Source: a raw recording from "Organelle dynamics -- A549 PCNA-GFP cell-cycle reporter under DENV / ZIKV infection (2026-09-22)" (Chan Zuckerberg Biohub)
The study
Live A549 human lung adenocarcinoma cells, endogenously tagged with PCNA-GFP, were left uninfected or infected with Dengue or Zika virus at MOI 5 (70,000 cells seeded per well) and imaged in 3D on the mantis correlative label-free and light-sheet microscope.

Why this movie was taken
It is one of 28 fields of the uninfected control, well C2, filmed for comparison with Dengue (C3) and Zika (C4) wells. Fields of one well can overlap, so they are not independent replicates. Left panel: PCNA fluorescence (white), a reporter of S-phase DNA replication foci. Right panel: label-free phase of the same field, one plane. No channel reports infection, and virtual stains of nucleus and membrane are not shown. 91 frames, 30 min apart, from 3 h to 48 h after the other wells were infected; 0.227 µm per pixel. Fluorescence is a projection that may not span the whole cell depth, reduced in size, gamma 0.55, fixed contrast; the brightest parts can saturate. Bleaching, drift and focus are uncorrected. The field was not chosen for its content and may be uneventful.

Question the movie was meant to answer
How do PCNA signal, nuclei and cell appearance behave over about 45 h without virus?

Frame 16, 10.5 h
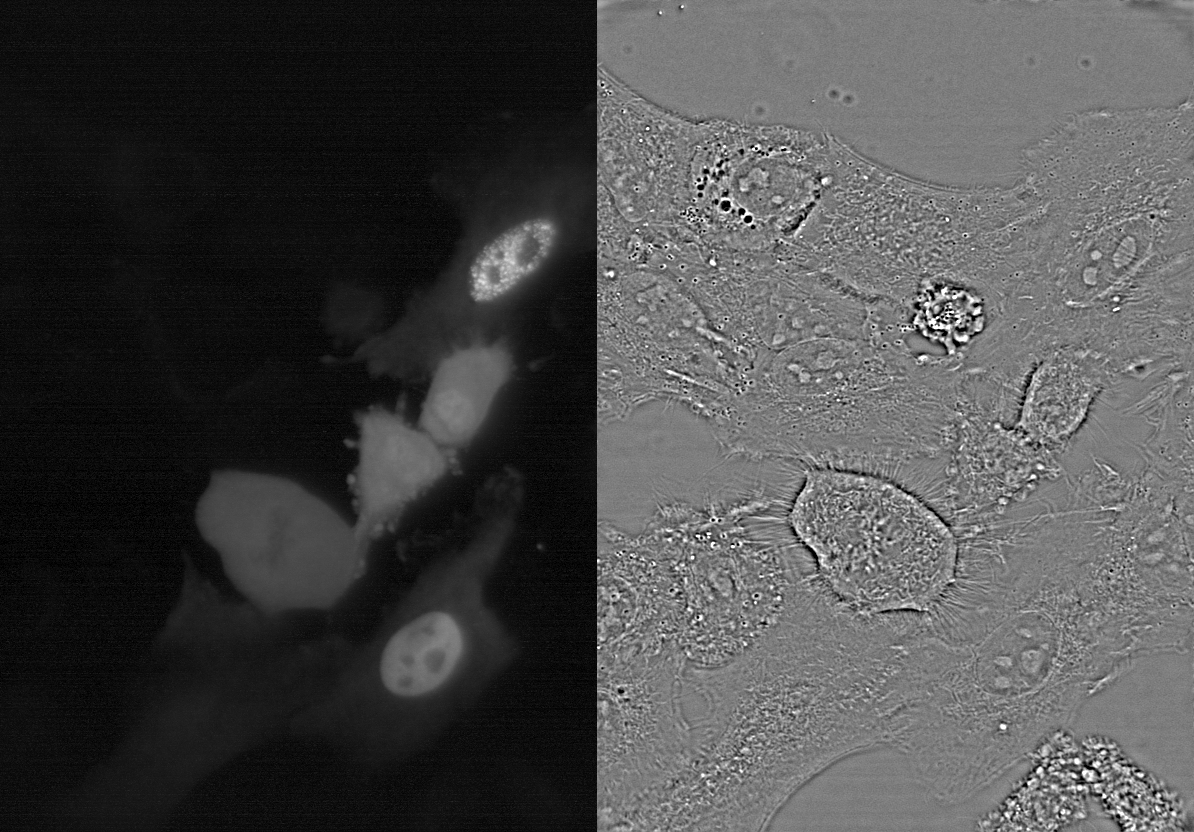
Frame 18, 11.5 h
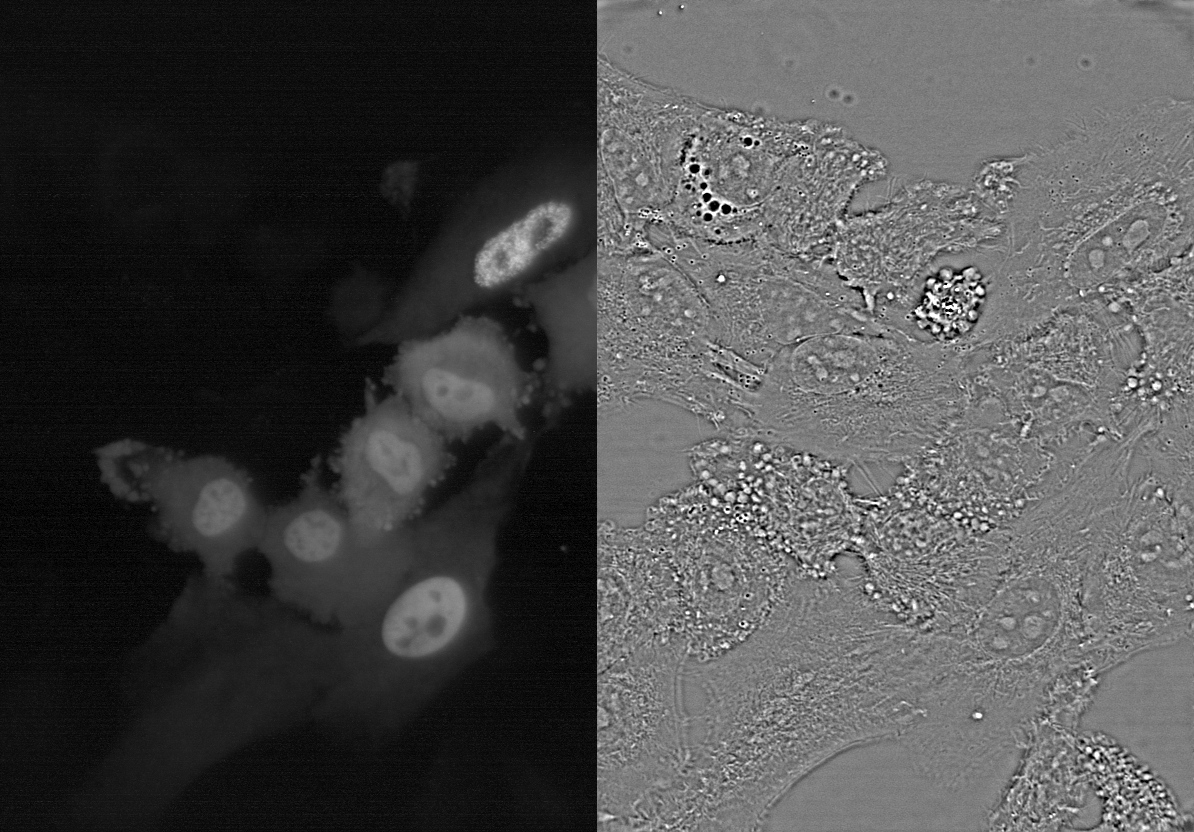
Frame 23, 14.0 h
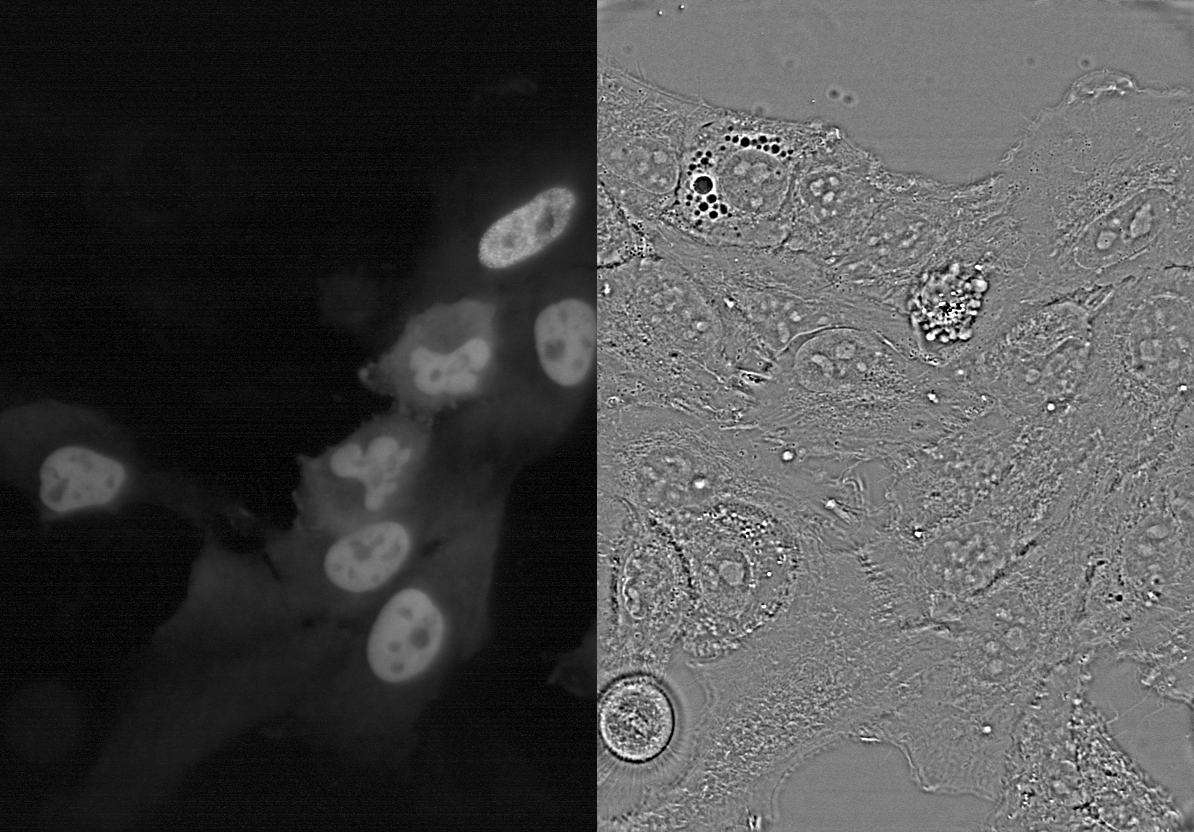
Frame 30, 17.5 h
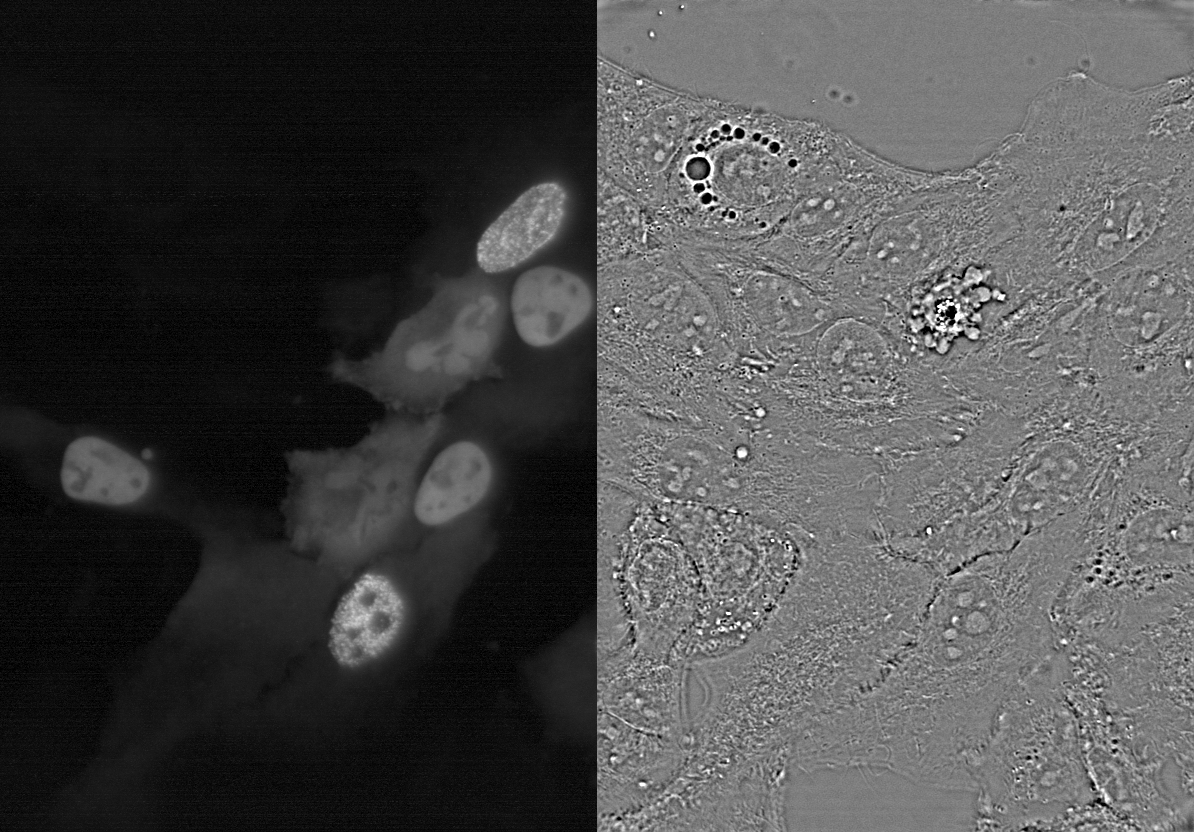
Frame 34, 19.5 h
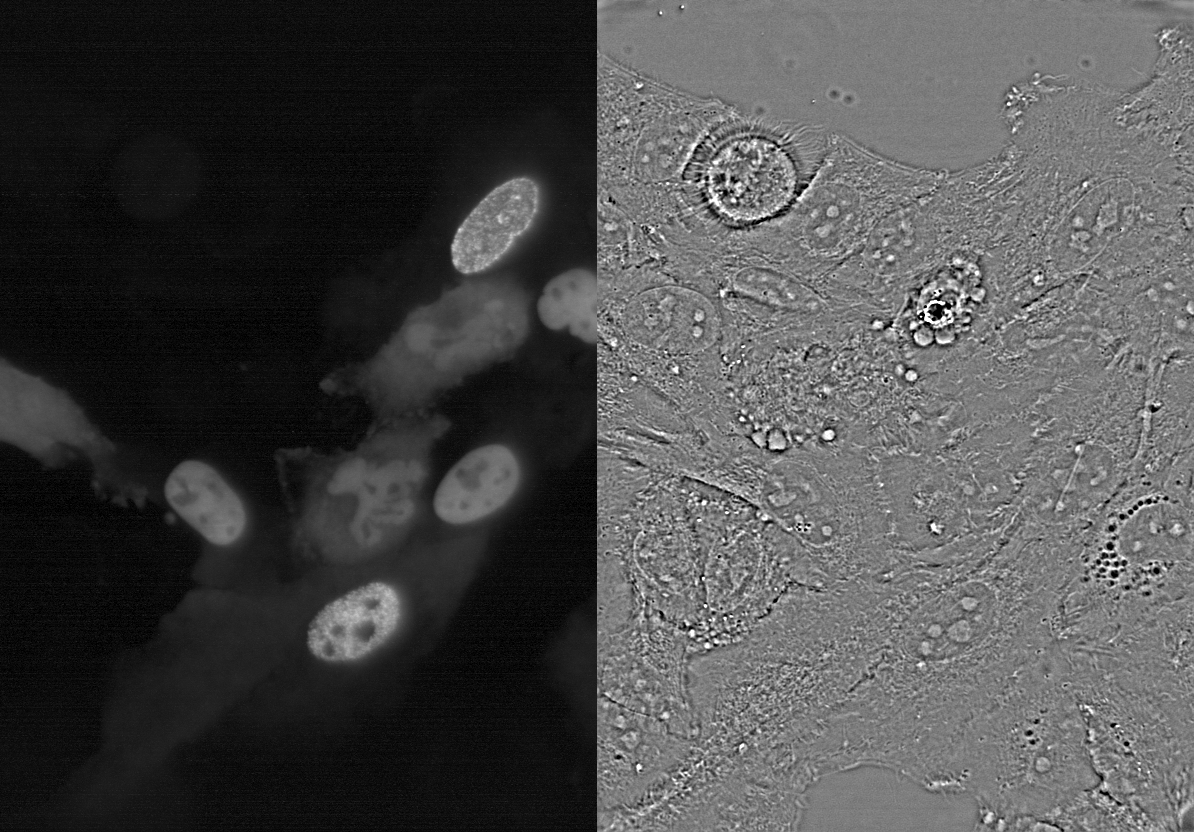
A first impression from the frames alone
Nuclear lobing passes through mitosis with apparently full penetrance and becomes more severe. Frames: both central daughters form lobed nuclei. After they divide at 39.5-40.5 h, the nuclei of apparently all four of their daughters emerge as clusters of rounded lobes. The lower-left/oval family, tagged alongside them, keeps smooth nuclei through its next division. The first generation starts with fairly smooth nuclei at 11.5 h and folds by 14 h with lobes still joined, whereas the second looks fragmented as soon as its nuclei become visible. Both mothers show a narrow, straight PCNA-excluding bar at metaphase, with no gross misalignment at this resolution. Inference: the bars make gross congression failure less likely and favour a heritable defect in late segregation, envelope assembly or lamina.

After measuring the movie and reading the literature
Misshapen nuclei recur in one cell family
In uninfected lung cancer cells, two sister cells grew misshapen nuclei that largely rounded up before dividing, yet all four of their daughters again had lobed nuclei; because this is one family, and similar nuclei also arise elsewhere in the well from normal-looking mothers, inheritance is possible but not shown.

First, what is missing. Inheritance would need the rate of lobed births from lobed and smooth mothers, matched for birth time. That was not measured, and mechanism cannot be tested without 3D, chromatin and lamina markers. The claim kept is therefore narrow: in one family, 4 of 4 granddaughters of two lobed sisters are lobed, 3 of them with usable contours.

That much holds. One tagged A549 cell divides at 10-10.5 h and both daughters acquire deformed nuclei. They can be followed to their own divisions at 39-40.5 h, and all four granddaughters are lobed by 44-48 h. Two neighbours born meanwhile in the same frames are smooth, with solidity 0.98.

Two parts of the description change on measurement. Lobing is not plainly worse in the second generation: its outlines fall to 0.71-0.84, but the contours are approximate and the first generation was comparably distorted at S-phase entry. And the deformation largely fills out before division, to about 0.95, unevenly and with small lobes remaining. What may pass through mitosis is a tendency, not a shape.

First-generation nuclei look compact an hour after division and fold over the next hours. Nuclear PCNA then drops by about a third in 30 minutes in one sister and by half over two hours in the other, beside an unchanged neighbour. The sequence resembles bleb formation and rupture (PMC13761373), but a matching cytoplasmic rise was seen in only one sister, so rupture is an untested inference. So is a late-mitotic fault: with one metaphase frame per cell, the bar excludes little.

The other uninfected fields weaken inheritance. Smooth or indented mothers give lobed or folded daughters in 4 of 4 fields. Of four other lobed, folded or blebbed mothers, none gave all-lobed daughters, and 2 of 8 daughters were clearly lobed. Against that, two near-smooth daughters were still mildly irregular (0.94, 0.92), some of these mothers were milder, and 4 of 4 is more than that background predicts. The fields share one well.

Projection does not create the lobes, which persist, move and replicate, but could make joined lobes look separate or exaggerate severity.

The likeliest account is a chance cluster of a recurring post-mitotic abnormality (about 45%), with a real family predisposition possible (about 30%) and imaging stress as a possible contributor.

Recurring nuclear defects across generations are known for micronucleated HeLa cells (PMC7502055, PMC9968706), and lobed daughters for KIF22 mutants (PMC9302971). What is left as new is this single untreated family. The archive's lineage graph over 28 control fields could run the missing test.

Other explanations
1) Heritable predisposition in this family (lamina, aneuploidy, segregation), about 30%. For: 2/2 then 4/4, smooth neighbours in the same frames. Against: one family, two second-generation divisions, chosen after the fact; first mother looked ordinary apart from one concavity in G2; 0 of 4 comparison mothers affected all daughters. 
2) Recurrent anaphase or envelope-assembly defect, about 15% (overlaps 1). For: generation 2 looks multi-bodied within 1-3 h. Against: generation 1 looks compact at 1 h and folds later. Untested: no chromatin marker, 30 min sampling. 
3) Imaging or culture stress, about 20% as a contributor. For: by eye, lobed daughters seem commoner among births after about 33 h (not formally counted). Against: generation 1 was born at 10.5 h; many late births are smooth (E, F; 0137 near f62-64, 0.92-0.98). No unimaged control. 
4) Projection overlap or display artefact as the whole cause, under 5%: lobes persist for hours, move with the cells and carry replication foci. Projection could still make joined lobes look separate, exaggerate severity in the crowded generation 2, or hide lobes before mitosis. 
5) Folding around a juxtanuclear PCNA-poor zone seen in the concavity in both generations; identity unknown; could act under any of the above. 
The PCNA drop could be changed import, turnover or depth in the projection rather than rupture. Probabilities overlap and are judgements.

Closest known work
NEAREST, for recurrence: PMC7502055 (opened, passages) and PMC9968706 (opened, passages): live lineages of micronucleated HeLa cells over generations; micronuclei persist, reincorporate or newly form, and mitotic errors rise. Same: nuclear defects recur in daughters, incompletely. Differs: micronuclei, mostly genotoxic treatment.
NEAREST, for shape: PMC9302971 (opened, passages): KIF22 mutants fail in anaphase and give lobed, fragmented daughter nuclei; solidity is measured (control 5th percentile 0.939); live control divisions show defects in 6%, mutants 64-68%; lobed nuclei retained an NLS reporter. Differs: induced mutation, HeLa, no two-generation lineage in the passages read.
PMC13761373 (opened, passages): blebs form typically within 12 h of mitosis, precede rupture, often last until mitosis. Differs: blebs in mouse fibroblasts.
PMC4350100 (opened, passages): YB-1 loss gives microtubule-dependent nuclear lobulation at G1 onset.
PMC6548778 (opened, passages): peroxide in mitosis alters nuclear shape via PP2A.
PMC10322708, PMC6051344 (abstracts only): heritable consequences of abnormal nuclei; segregation errors of micronuclear chromosomes.
LEFT AS NEW: only the single untreated A549 family in which lobing fills out before mitosis and reappears in 4 of 4 granddaughters.

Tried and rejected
Otsu in circular windows and a local-mean threshold cut or merged touching nuclei. In a check several values are rejected because nucleoli or neighbours broke the outline (0075 f38, f41, f56, f68; 0080 third d7, d67 second and d67L; 0137 giant; main ov). Polygon-limited thresholding is approximate and failed for daughter B. Point-sampled nucleus/cytoplasm ratios were unstable and do not show a clean fall in U; this counts against a confident rupture claim. An early-versus-late rate of lobed births was not computed because too few contours were reliable. Also seen, not pursued: in 0075 two divisions (about f29-32, f47-50) seem to leave one cell with no visible nucleus and one with two nuclei.

